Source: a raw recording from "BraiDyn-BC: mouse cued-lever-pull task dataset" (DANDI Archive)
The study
A data collection, with 25 mice imaged across the dorsal cortex over 15 sessions while water-restricted and head-fixed, learning to pull a lever with the right forelimb after a tone for water. The same mice were also imaged at rest and, under anaesthesia, during sensory stimulation.

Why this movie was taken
It is one resting-state recording of many, made after training day 7 with the animal satiated; no tones or rewards, lever free to pull. Awake female VG1-GC#125 (VGluT1-Cre::Ai162, 203 days old); GCaMP6s in excitatory neurons, seen through intact skull, reports population activity, not single cells. Olfactory bulbs top, visual cortex bottom, left hemisphere left. Left panel: blue-excited fluorescence, fixed contrast. Right panel: blue dF/F minus violet (calcium-insensitive) dF/F, brighter = more active, against each pixel's 25th percentile in this clip, -5.2% (black) to +40.6% (white); some blood-flow signal may remain on vessels. Motion-corrected by the authors; no bleaching correction stated. Clip 0 to 59.4 s, 199 frames, about 0.3 s apart, each averaging 9 raw frames, which blurs faster events; excerpt from late in a longer recording. Scale not recorded. Lever pulled 56.8-59.1 s; no licks detected. Load-sensor body movement (1 = session average) is mostly 0.2-0.9, with 1.2 at 40-42 s and 2.2 then 1.8 from 56 s. Not selected for content, so may be uneventful.

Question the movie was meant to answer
How does activity across the dorsal cortex vary over time in an awake mouse outside the task, and how does it relate to the animal's movement?

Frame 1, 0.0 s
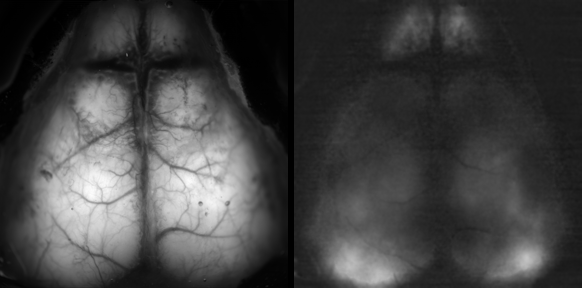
The dorsal cortex of an awake, satiated mouse is being filmed through intact skull, with the olfactory bulbs ahead, frontal motor areas behind them, then somatosensory cortex, and visual and retrosplenial cortex at the back. Excitatory neurons carry GCaMP6s, so each pixel sums calcium from many cell bodies, dendrites and axons. Callosal axons and shared thalamic and neuromodulatory input normally make the two hemispheres fluctuate together, and in other awake mice movement and arousal drive broad cortical activation. With no tone or reward, this clip asks how activity wanders by itself and what changes when the body moves or the lever is pulled.

At this moment activity is regional. Excitatory populations in posterolateral visual cortex are well above their low baseline on both sides, over a wider area on the left, and both olfactory bulbs are also raised, perhaps with breathing or sniffing. Somatosensory and parietal cortex is only modestly active, while frontal motor and midline retrosplenial cortex sit near baseline. Quiet motor areas fit an animal moving little. The visual activity could be spontaneous or light-driven; one frame cannot say. Dark lines match surface vessels, where absorption and imperfectly corrected blood flow distort the neural signal.

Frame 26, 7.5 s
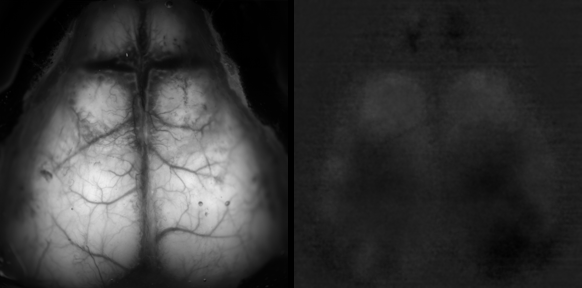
The cortex passes through a quick series of bilateral frontal bursts while visual activity winds down. Excitatory populations in visual cortex fall by about half over 2 s, then stay 10 to 16% above baseline until 4.8 s. Meanwhile anterolateral frontal cortex flares on both sides at 1.5 and 3.0 s, to about 20 to 25%. At 3.6 s most of both hemispheres is weakly raised, and the olfactory bulbs peak at 4.2 s as frontal cortex quietens. A far broader burst at 4.8 s then recruits frontal, lateral and somatosensory cortex, and a frontal-lateral hump follows at 5.4 to 5.7 s. By 6.3 s visual and somatosensory cortex and the bulbs lie below baseline, most deeply in right visual cortex. At 6.9 s frontal and lateral cortex burst again, above 30% at the frontal focus, with somatosensory cortex barely joining; by 7.5 s only a faint frontal remnant is left.

Load-sensor movement stays low and the lever is not pulled, so large body movement is an unlikely cause. Shared thalamocortical or arousal input, or whisking and sniffing the sensor would miss, could recruit both hemispheres. The troughs probably reflect reduced firing, though delayed blood-volume changes left after correction could deepen them.

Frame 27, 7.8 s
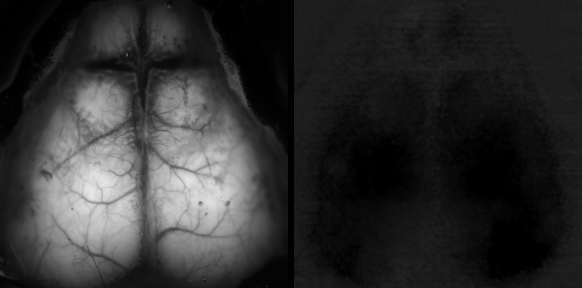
The dorsal cortex finishes falling silent after the 6.9 s burst, so the slight frontal elevation at 7.5 s was the tail of that burst. Within about 0.3 s excitatory populations in somatosensory cortex of both hemispheres, and in lateral visual cortex, most strongly on the right, fall to or near the bottom of the display range. Frontal motor cortex loses its remnant and settles just below baseline. Medial and retrosplenial cortex dips less, and the olfactory bulbs do not join the fall.

The matched timing across hemispheres points to a shared cause, probably a synchronous pause in thalamocortical and callosal drive that lets GCaMP6s fluorescence decay. Somatosensory cortex goes just as low although it hardly took part in the burst, so local exhaustion from strong firing cannot be the whole cause. The drop is rather fast for a blood-volume change alone, though residual haemodynamics may add to its depth. Low load-sensor movement and an unpulled lever are consistent with a quiet mouse, but one step cannot tell a lasting lull from a passing fluctuation.

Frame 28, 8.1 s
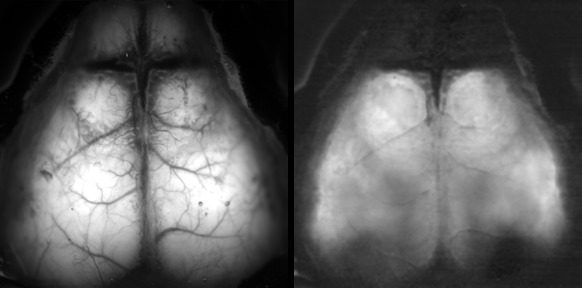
The dorsal cortex leaves its lull in an abrupt, near-synchronous bilateral burst, only 1.2 s after the one at 6.9 s. Within one 0.3 s step, excitatory populations in frontal motor and lateral somatosensory cortex on both sides climb from near or below baseline to well above it, with a hot spot in left frontal cortex. Retrosplenial cortex rises moderately. The central somatosensory-parietal patches, deepest in the trough, climb by about as much as right anterolateral frontal cortex but reach a lower level, while posterolateral visual cortex and the olfactory bulbs stay low. This regional pattern, with raw GCaMP6s fluorescence rising too, argues against a lamp flicker or blood-volume change.

The lull was therefore a passing fluctuation, and the network needed little more than a second to recover. Neurons released from a shared pause probably fired together, spread by callosal and thalamocortical loops; sampling is too coarse to find a starting site. Load-sensor movement is low and the lever unpulled, but whisking or facial movement could contribute. Some GCaMP6 lines show brief bilateral interictal-like events, largest in anterolateral cortex [PMC5604087]; how fast this burst decays will help judge that.

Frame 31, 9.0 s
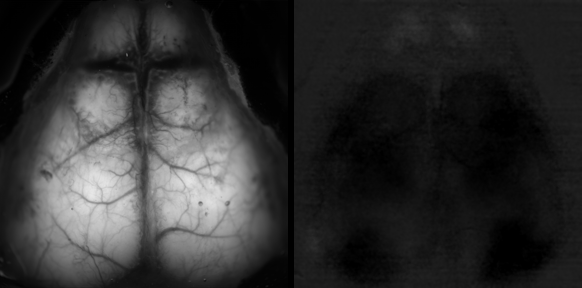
The burst collapses almost as abruptly as it began, and excitatory populations across both hemispheres return to a lull. GCaMP6s signal falls by roughly half in the 0.3 s after 8.1 s, is near baseline at 8.7 s with only weak remnants in frontal and lateral cortex, and by 9.0 s is below baseline in frontal and somatosensory cortex. Visual cortex, most deeply on the right, reaches the display floor again. With a sensor this slow to decay, firing must have stopped soon after the peak.

The olfactory bulbs rise at 8.4 s while cortex is already falling and stay faintly raised, so they follow a different time course, perhaps through sniffing or delayed cortical feedback.

Burst then silence probably reflects recurrent excitation cut short by inhibition or synaptic fatigue; rising blood volume could deepen the trough. Such brevity is compatible with an interictal-like event but also with an up-down fluctuation of drowsy rest. Load-sensor movement remains low and the lever unpulled.

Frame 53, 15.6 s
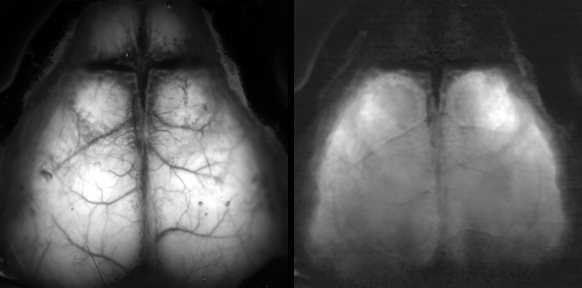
The dorsal cortex fires two more bilateral bursts, at 11.4 and 15.6 s, with different maps. Before the first, the olfactory bulbs peak at 10.2 s while cortex is low, anterolateral frontal cortex flickers at 10.5 s, and at 11.1 s a small patch of right parietal-somatosensory cortex is active with a weaker mirror patch on the left. Within the next 0.3 s nearly all dorsal cortex surges, visual and retrosplenial areas included, strongest in left posterolateral cortex. The burst holds at 11.7 s and is over by 12.3 s, while the bulbs sink below baseline. By 13.2 to 14.4 s frontal and anterolateral populations are slightly raised as visual cortex dips.

The second burst builds over 0.6 s and is strongest in anterolateral frontal cortex, especially on the right, and along the lateral margins; far posterior cortex and the bulbs respond least. Raw GCaMP6s fluorescence rises in both.

The recurrence makes a repeatable network event more likely, probably recurrent excitation escaping a quiet state, but the changing map and low load-sensor movement do not separate interictal-like activity from arousal or unsensed facial movement. The bulbs peaking alone, then falling during a burst, weaken the idea that cortical feedback drives them.

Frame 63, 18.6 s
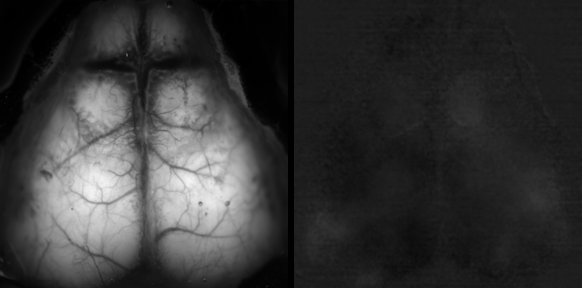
The 15.6 s burst ends as abruptly as the one at 8.1 s. Within 0.6 s of the surge, excitatory populations are near baseline, with only weak bilateral remnants in lateral frontal cortex, where it was strongest. By 16.5 s frontal and somatosensory populations dip below baseline. This fall is fast for GCaMP6s, so firing probably stopped at or just after the peak, through recruited inhibition or synaptic depression. Repeated brief, bilateral bursts with silences after them keep an interictal-like event plausible, though electrical recording would be needed to confirm it.

The olfactory bulbs activate after the cortex, from 16.5 s to a maximum near 17.1 s, and subside by 17.7 s. They rose 0.3 s after the 8.1 s burst but fell after the 11.4 s one, so the timing is inconsistent, and slow changes in sniffing or arousal explain it as well as cortical feedback does.

By 18.0 s weak activity returns in medial frontal, retrosplenial and right lateral cortex; by 18.6 s it persists mainly in right frontal and lateral cortex, suggesting ordinary regional fluctuations. Load-sensor movement remains low.

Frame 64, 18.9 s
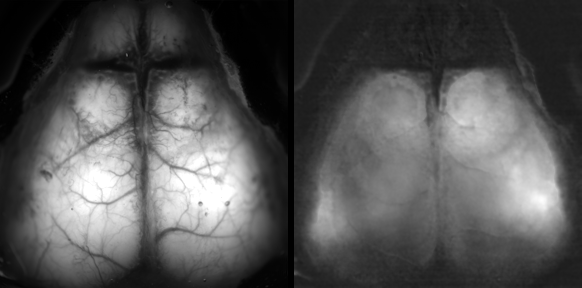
Another bilateral burst erupts within one 0.3 s step, 3.3 s after the last. Gaps between the broad bursts so far range from 1.2 to 4.2 s, so these events recur irregularly. Excitatory populations rise across frontal motor and somatosensory cortex on both sides, more strongly on the right. The peak is now in right posterolateral cortex, around the barrel-auditory border, with a weaker mirror focus on the left. Far posterior visual cortex rises less and the olfactory bulbs do not join. Raw GCaMP6s fluorescence rises too.

The right frontal and lateral patches faintly active at 18.6 s are among the strongest sites now, so they may have been the start of this burst and not the ordinary fluctuations I suggested. Probably local recurrent excitation crossed a threshold and spread through callosal and thalamocortical loops.

The hot spot keeps moving: left frontal at 8.1 s, left posterolateral at 11.4 s, right frontal at 15.6 s. This argues against one fixed focus but not against interictal-like activity. A whisker twitch or a sound could also have recruited the lateral foci; load-sensor movement remains low.

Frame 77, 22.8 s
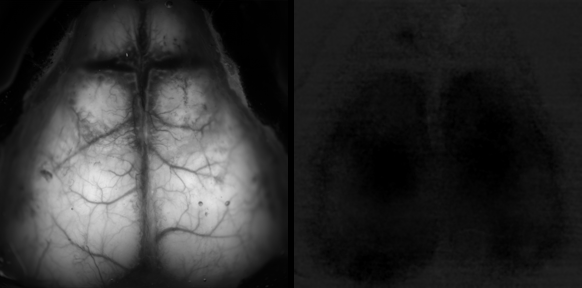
The 18.9 s burst is over by 19.5 s, leaving only a faint remnant at its right posterolateral focus, and by 20.1 s excitatory populations in somatosensory and parietal cortex are below baseline.

The next burst starts from local activity. From 20.7 to 21.3 s left lateral and left frontal populations climb slowly, with weaker patches in somatosensory, right lateral and visual cortex. Between 21.3 and 21.6 s frontal, lateral and somatosensory cortex of both hemispheres ignite, and the burst peaks at 21.9 s, strongest in left frontal and left lateral cortex. It falls to about a third of its peak by 22.2 s and ends in a deep bilateral trough by 22.8 s. Raw GCaMP6s fluorescence follows it. Apart from its slow foreshadowing, this is as strong and brief as the other bursts; recurrent excitation probably grew on the left before the network crossed threshold and callosal loops recruited the right.

The olfactory bulbs rise briefly at 20.1 s and peak at 21.3 s, just before the cortex ignites, so they do not simply follow bursts. Changes in sniffing or arousal remain the better guess. Load-sensor movement remains low.

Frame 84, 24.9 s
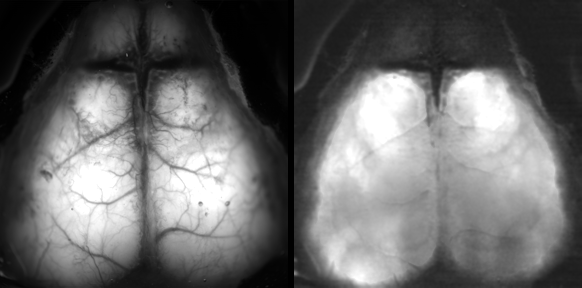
The dorsal cortex goes from a regional visual event to the strongest bilateral burst so far. At 23.1 s excitatory populations in visual cortex activate on both sides, more widely and strongly on the right, while somatosensory and frontal cortex stay near the display floor, so silence is not imposed on every area at once. Visual activity then weakens, and by 24.3 s it is strongest in left posterior visual cortex. Frontal and lateral populations rise together at 24.6 s, and 0.3 s later nearly all dorsal cortex surges, saturating the display in frontal motor cortex. Raw GCaMP6s fluorescence rises too.

The left posterior patch becomes a second hot spot, suggesting that already active populations can be recruited most strongly. The symmetrical frontal rise probably marks recurrent excitation approaching threshold, although an arousal or facial-movement signal could do the same. Load-sensor movement remains low. This abrupt surge keeps the interictal-like possibility open, but its decay must be seen.

The olfactory bulbs rise only about 5% as cortex surges; this faint glow could be scattered cortical light.

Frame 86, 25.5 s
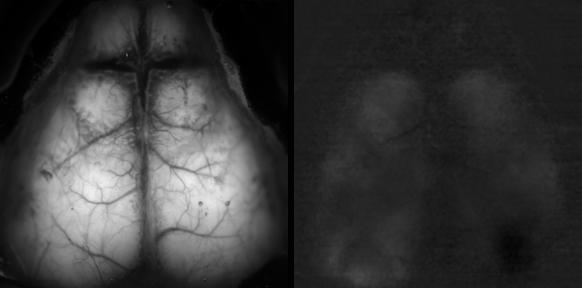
The 24.9 s burst collapses within 0.6 s, as steeply as most of the weaker ones, so its strength did not prolong it. Excitatory populations in frontal motor cortex fall from display saturation to moderate activity by 25.2 s and sit just above baseline by 25.5 s. Raw GCaMP6s fluorescence dims too. Firing probably stopped at or near the peak, through strong recruited inhibition or synaptic depression.

Bursts of very different size and with different build-ups thus share one brief time course, which suggests a common all-or-none recruitment and shut-off. That keeps interictal-like activity plausible but unproven without electrical recording.

The decay is regional. Frontal and left posterior visual cortex, both hot spots, keep faint activity, while a right posterolateral visual patch, weakly recruited at the peak, falls below baseline first. It may be refractory after its 23.1 s activation, or local blood volume may deepen its trough.

Both olfactory bulbs are clearer at 25.2 s, while cortex falls, then fade by 25.5 s. Scattered cortical light, which I suggested, cannot explain that rise alone. Load-sensor movement remains low.

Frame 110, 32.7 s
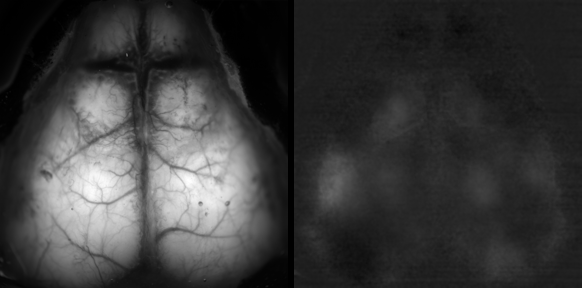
The dorsal cortex fires again almost at once, at 26.1 and 27.9 s, and then only a restricted frontal event. Just 1.2 s after the strongest burst, and straight from a trough, excitatory populations in frontal cortex and the posterolateral margins surge on both sides at 26.1 s; the posterolateral activity at 26.7 s is its fading tail. At 27.9 s frontal and lateral cortex surge once more. Exhaustion after a large burst therefore clears within about a second, which limits how long synaptic depression can hold the network.

By 28.8 to 29.1 s somatosensory and medial frontal populations lie near the display floor, while right visual cortex is active and anterolateral frontal cortex fades last. Recovery differs by region, probably through local inhibition. At 30.3 s only anterolateral frontal cortex peaks, on both sides, with a second smaller peak at 30.9 s: a partial event that does not recruit the rest of the cortex.

The bulbs rise during and after both bursts and again at 31.5 to 31.8 s with weak, diffuse cortical activity, so their link with bursts is loose. By 32.7 s they are below baseline and activity is local, strongest in left posterolateral cortex. Load-sensor movement remains low.

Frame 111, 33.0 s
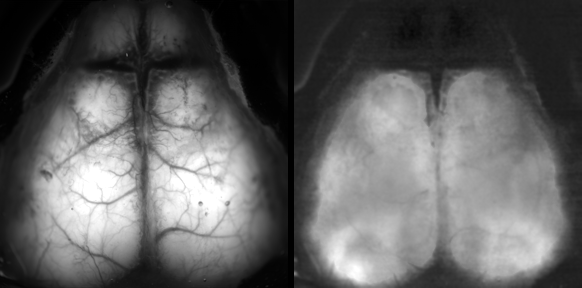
The dorsal cortex fires another strong bilateral burst, this time weighted toward the back. Within one 0.3 s step excitatory populations across both hemispheres leave near-baseline levels, peaking in posterolateral visual cortex on both sides and near display saturation on the left. Raw GCaMP6s fluorescence rises too. Frontal, lateral somatosensory and retrosplenial cortex join strongly, with little sign of spread at this sampling.

Left visual cortex was among the quietest areas at 32.7 s, while the active left lateral patch is not the peak now. Prior activity therefore does not predict the hot spot; rested, less depressed synapses may respond more strongly, or a visual or arousal input may have added drive.

The olfactory bulbs stay below baseline beside a bright frontal cortex, further weakening the scattered-light explanation. This burst comes 5.1 s after the last broad one. Intervals have run from 1.2 to 5.1 s, many near 3 s, so a recovery process may favour that spacing without acting as a clock. Load-sensor movement remains low.

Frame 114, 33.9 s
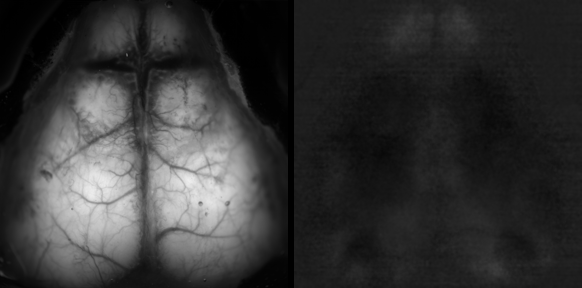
The 33.0 s burst shuts down as steeply as most others, so a posterior peak does not change how these events end. Excitatory populations are still broadly active at 33.3 s, with the visual hot spots leading. By 33.6 s they keep only weak remnants in medial, left lateral and visual cortex. By 33.9 s frontal and somatosensory cortex are below baseline on both sides, and raw GCaMP6s fluorescence has dimmed too. Recruited inhibition or synaptic depression probably stopped the firing.

The trough is patterned. Midline cortex stays near baseline, while a small patch within each visual cortex becomes especially dark. Both patches were less active than their surround at the peak, so local depression from strong firing does not easily explain their depth; inhibition or residual blood-volume change might.

Both olfactory bulbs begin to rise at 33.9 s, about 0.9 s after the peak. Their delay has varied from burst to burst, and at 21.3 s they peaked before one. Such variability fits changes in breathing, sniffing or arousal better than fixed-delay cortical feedback. Load-sensor movement remains low.

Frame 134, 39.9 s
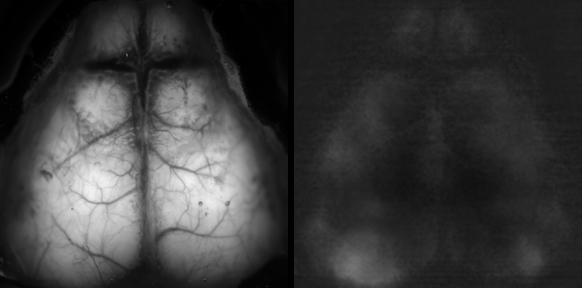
The dorsal cortex fires a bilateral burst that splits front from back, then settles into several seconds of weak regional activity. The olfactory bulbs peak at 34.2 to 34.5 s with cortex near baseline. At 34.8 s excitatory populations in somatosensory cortex are active on both sides, more on the right, with right posterior visual cortex; by 35.4 s activity has moved to left lateral and medial frontal patches. At 35.7 s frontal and lateral cortex surge and hold through 36.0 s while visual cortex stays low. By 36.9 s the balance reverses: frontal and somatosensory cortex fall to or below baseline while visual cortex activates, broadly on the left but only in a small patch on the right. The left had been silent at 34.8 s while the right was active, so its stronger response fits local recovery from depression, though delayed visual or arousal drive could also explain it.

From 37.8 to 39.9 s activity stays weak everywhere, including in midline retrosplenial cortex at 39.0 s; by 39.9 s visual cortex leads again, more on the left, with the bulbs slightly raised. This pause without a burst is longer than 3 s, so nothing paces the bursts strictly. Load-sensor movement is low.

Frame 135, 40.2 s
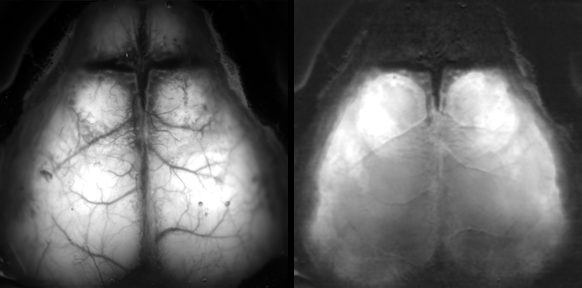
The dorsal cortex fires a further bilateral burst, among the strongest so far and the first to coincide with raised body movement. Within one 0.3 s step, excitatory populations go from weak regional activity to a surge that saturates the display in left anterolateral frontal cortex, with a slightly weaker mirror focus on the right. Lateral somatosensory cortex joins strongly and parietal cortex moderately. Medial visual cortex is among the least recruited areas, and the left visual patch that led at 39.9 s does not rise at all, so activity there again did not set the hot spot. Raw GCaMP6s fluorescence rises too, while the olfactory bulbs fall slightly.

Load-sensor movement averages 1.2 over 40 to 42 s, but the image is displaced no more than in bursts with low readings, so no large jolt accompanies the onset. Motor cortex may be driving a movement or receiving movement-related feedback, or the burst itself may trigger a twitch; the order is unresolved. Earlier bursts with low load-sensor readings show that large body movement is not required.

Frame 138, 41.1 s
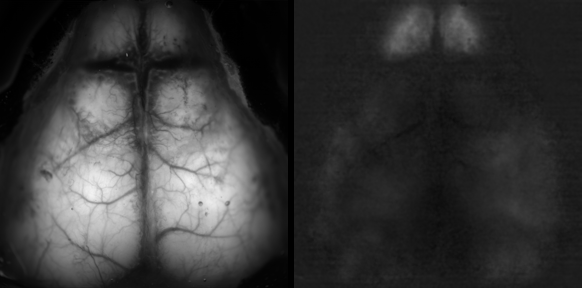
The 40.2 s burst ends over about 0.9 s, a little more slowly than most of the abrupt ones. At 40.5 s excitatory populations in frontal and lateral cortex are still strongly active. The left anterolateral hot spot loses its lead, and right lateral somatosensory cortex becomes comparably strong. Activity is modest by 40.8 s, and by 41.1 s frontal and midline cortex is at or slightly below baseline, with faint remnants in lateral and posterolateral cortex, more on the right. Movement-related sensory feedback may have prolonged lateral firing, before inhibition or synaptic depression ended it; but the bursts at 11.4 and 26.1 s faded slowly too, with low movement readings.

The load reading of 1.2 is an average to 42 s, so it cannot say whether the animal was still moving once the cortex fell quiet. A brief twitch within the burst and a movement outlasting it are both possible.

Both olfactory bulbs begin rising at 40.5 s and stay bright at 41.1 s beside silent frontal cortex, consistent with a change in sniffing or arousal around the movement.

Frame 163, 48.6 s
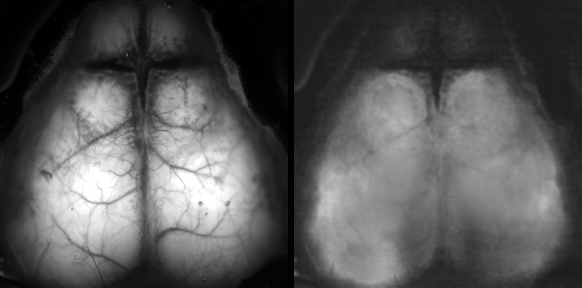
The dorsal cortex shifts between regional states and fires several bilateral bursts. At 42.3 s excitatory populations in frontal and somatosensory cortex are deeply quiet on both sides while right visual cortex is active. A weaker broad activation at 43.2 s favours left visual cortex instead. At 44.7 s a strong burst peaks in right lateral cortex, around the barrel-auditory border, with frontal and somatosensory cortex on both sides; its tail is still visible at 45.0 s, and a mostly posterior trough follows by 46.2 s. Anterolateral frontal cortex flares alone with visual cortex at 46.8 s, then a frontal-lateral burst follows at 47.7 s.

Only 0.9 s later, at 48.6 s, nearly the whole cortex surges, strongest along the lateral margins and in left posterolateral visual cortex; raw GCaMP6s fluorescence rises too. Much of right visual cortex, active at 47.4 s, responds less. The two visual cortices have now alternated twice, which supports local recovery from synaptic depression, although lateralised input is possible. Frontal cortex, by contrast, fires strongly at 47.7 s and again at 48.6 s.

The olfactory bulbs stay bright at 42.3 s but are below baseline from 43.2 to 44.1 s and at 47.4 s as cortex activates, perhaps reflecting slow breathing or arousal changes. Load-sensor movement is below average again, so these bursts need no large movement.

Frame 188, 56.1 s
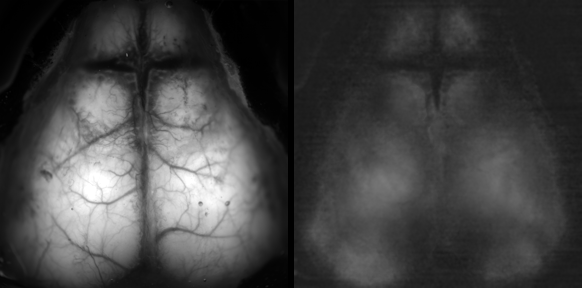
The dorsal cortex fires two more bursts and then enters a somatosensory state as movement begins. At 49.5 s, 0.9 s after the last burst, excitatory populations in frontal and lateral cortex surge on both sides, leaving visual cortex low; their tail is seen at 49.8 s with the olfactory bulbs up. By 50.7 s frontal and somatosensory cortex are at the display floor while visual cortex activates strongly on both sides, more on the left. The left was also stronger at 48.6 s, which weakens my idea that recovery from depression makes the sides alternate. Near-global quiet at 52.2 s gives way to weak left somatosensory and retrosplenial activity.

At 54.6 s lateral, frontal and somatosensory populations on both sides fire another strong burst, gone by 55.5 s, with the bulbs raised as it fades. Only visual cortex stays active at 55.8 s. Then, by 56.1 s, central somatosensory-parietal cortex, usually deepest in post-burst troughs, turns on afresh on both sides, with weaker medial frontal activity. Load-sensor movement jumps to 2.2 from 56 s, so limb or trunk feedback probably contributes. The lever pull starts 0.7 s later; bilateral activity suggests whole-body adjustment more than a right-forelimb command alone.

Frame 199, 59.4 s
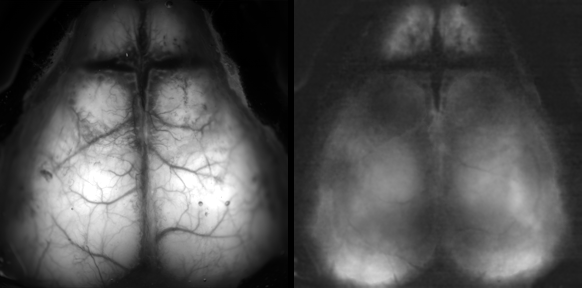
Body movement and the lever pull bring a sustained, regional state in place of the brief bursts. By 56.7 s, just before the pull, excitatory populations rise across somatosensory-parietal, visual and medial frontal cortex and both olfactory bulbs. By 57.0 to 57.3 s somatosensory activity peaks near 26% in a compact patch on each side, probably limb and trunk areas, while anterolateral frontal cortex, a frequent burst focus, stays near baseline. The patches decline slowly and still hold about 20% at 59.4 s, and visual cortex remains strongly active for over 2 s, so firing is probably continuing.

Limb and trunk feedback, with arousal boosting visual cortex, probably sustains this pattern; residual blood-volume change may shape its slow component. Near-symmetrical activity shows no clear left-hemisphere signature of a right-forelimb command. The bulbs rise from 56.4 s and reach 24% at 57.0 to 57.6 s, their highest level in the clip, about 2 s after the last burst and together with the movement, favouring sniffing or arousal over cortical feedback.

At 59.4 s, just after the pull, a right barrel-auditory border focus appears, perhaps from whisking or lever noise. Movement may suppress bursting, but one episode cannot establish that.

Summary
Excitatory neurons of the dorsal cortex are linked across the midline by callosal axons and share thalamic and neuromodulatory input, so the hemispheres mostly rose and fell together. The clip opened with activity in visual cortex and the olfactory bulbs (0.0 s); frontal cortex flared at 1.5 and 3.0 s while visual activity lasted to 4.8 s. From 4.8 s brief bilateral bursts recurred about eighteen times: 4.8, 6.9, 8.1, 11.4, 15.6, 18.9, 21.9, 24.9, 26.1, 27.9, 33.0, 35.7, 40.2, 44.7, 47.7, 48.6, 49.5 and 54.6 s. Gaps ran from 0.9 to 5.1 s, many near 3 s, so there was no fixed clock. Most bursts rose within 0.3 to 0.6 s, often peaked in frontal and lateral cortex, and collapsed within 0.6 to 0.9 s, probably through recruited inhibition or synaptic depression. Silence followed, often deepest in somatosensory-parietal or visual cortex. Between bursts activity was regional (23.1, 36.9, 50.7 s). From 56.1 s, with movement and the lever pull, somatosensory, visual and bulb activity was sustained while anterolateral frontal cortex stayed low.

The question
The movie answers this partly. It shows clearly that activity outside the task alternates between regional activity, brief bilateral bursts and lulls. Burst size did not follow the load sensor before 56 s (rank correlation 0.17 across 2 s bins, not significant), so large body movement is not required; whisking or small twitches could be missed. The 40.2 s burst coincided with modest movement, but a 2 s average cannot order them. The strong movement from 56 s accompanied a different, longer state, still present at 59.4 s. One such episode, one lever pull and no face or pupil record cannot establish cause, direction or a movement-specific map.

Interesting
1. Abrupt bursts with shifting hot spots. Interictal-like events in other GCaMP6 lines are bilateral, largest in anterolateral cortex and recur at about 0.1 to 0.5 Hz [PMC5604087], as here (0.3 Hz), but this line was not tested there. Against a fixed abnormal focus, the map varies and size is graded. By the same measure this clip had 17 large events narrower than 0.9 s, clips of two other resting mice 15 and 2, and two task clips of this mouse 0 and 3. The bursts thus occur in more than one mouse and may belong to quiet rest; up-down fluctuations of drowsiness would fit. I am confident that they are neural and bilateral, but unsure which. Electrocorticography with pupil imaging, and mice with expression delayed until adulthood, would test this.

2. The olfactory bulbs waxed and waned every few seconds, sometimes after a burst (17.1 s), before one (21.3 s), without one (10.2 s) or during movement (57.3 s). Averaged over bursts, they showed no clear lag beyond chance. This suggests sniffing or arousal more than cortical feedback; moderate confidence. Nasal airflow recording and silencing of olfactory cortex would separate them.

3. The opening map resembles the movement state at 59.4 s (spatial correlation 0.84): posterolateral visual cortex active, somatosensory cortex weaker, frontal cortex low. But the bulbs fell within 0.3 s of the start, and frontal flares came while visual activity was still raised, so opposition to bursting is not shown there. The cortex may enter one aroused state with or without large movement. Low confidence from two episodes. Comparing burst rate with pupil size and facial movement across sessions, including in darkness, would test it.

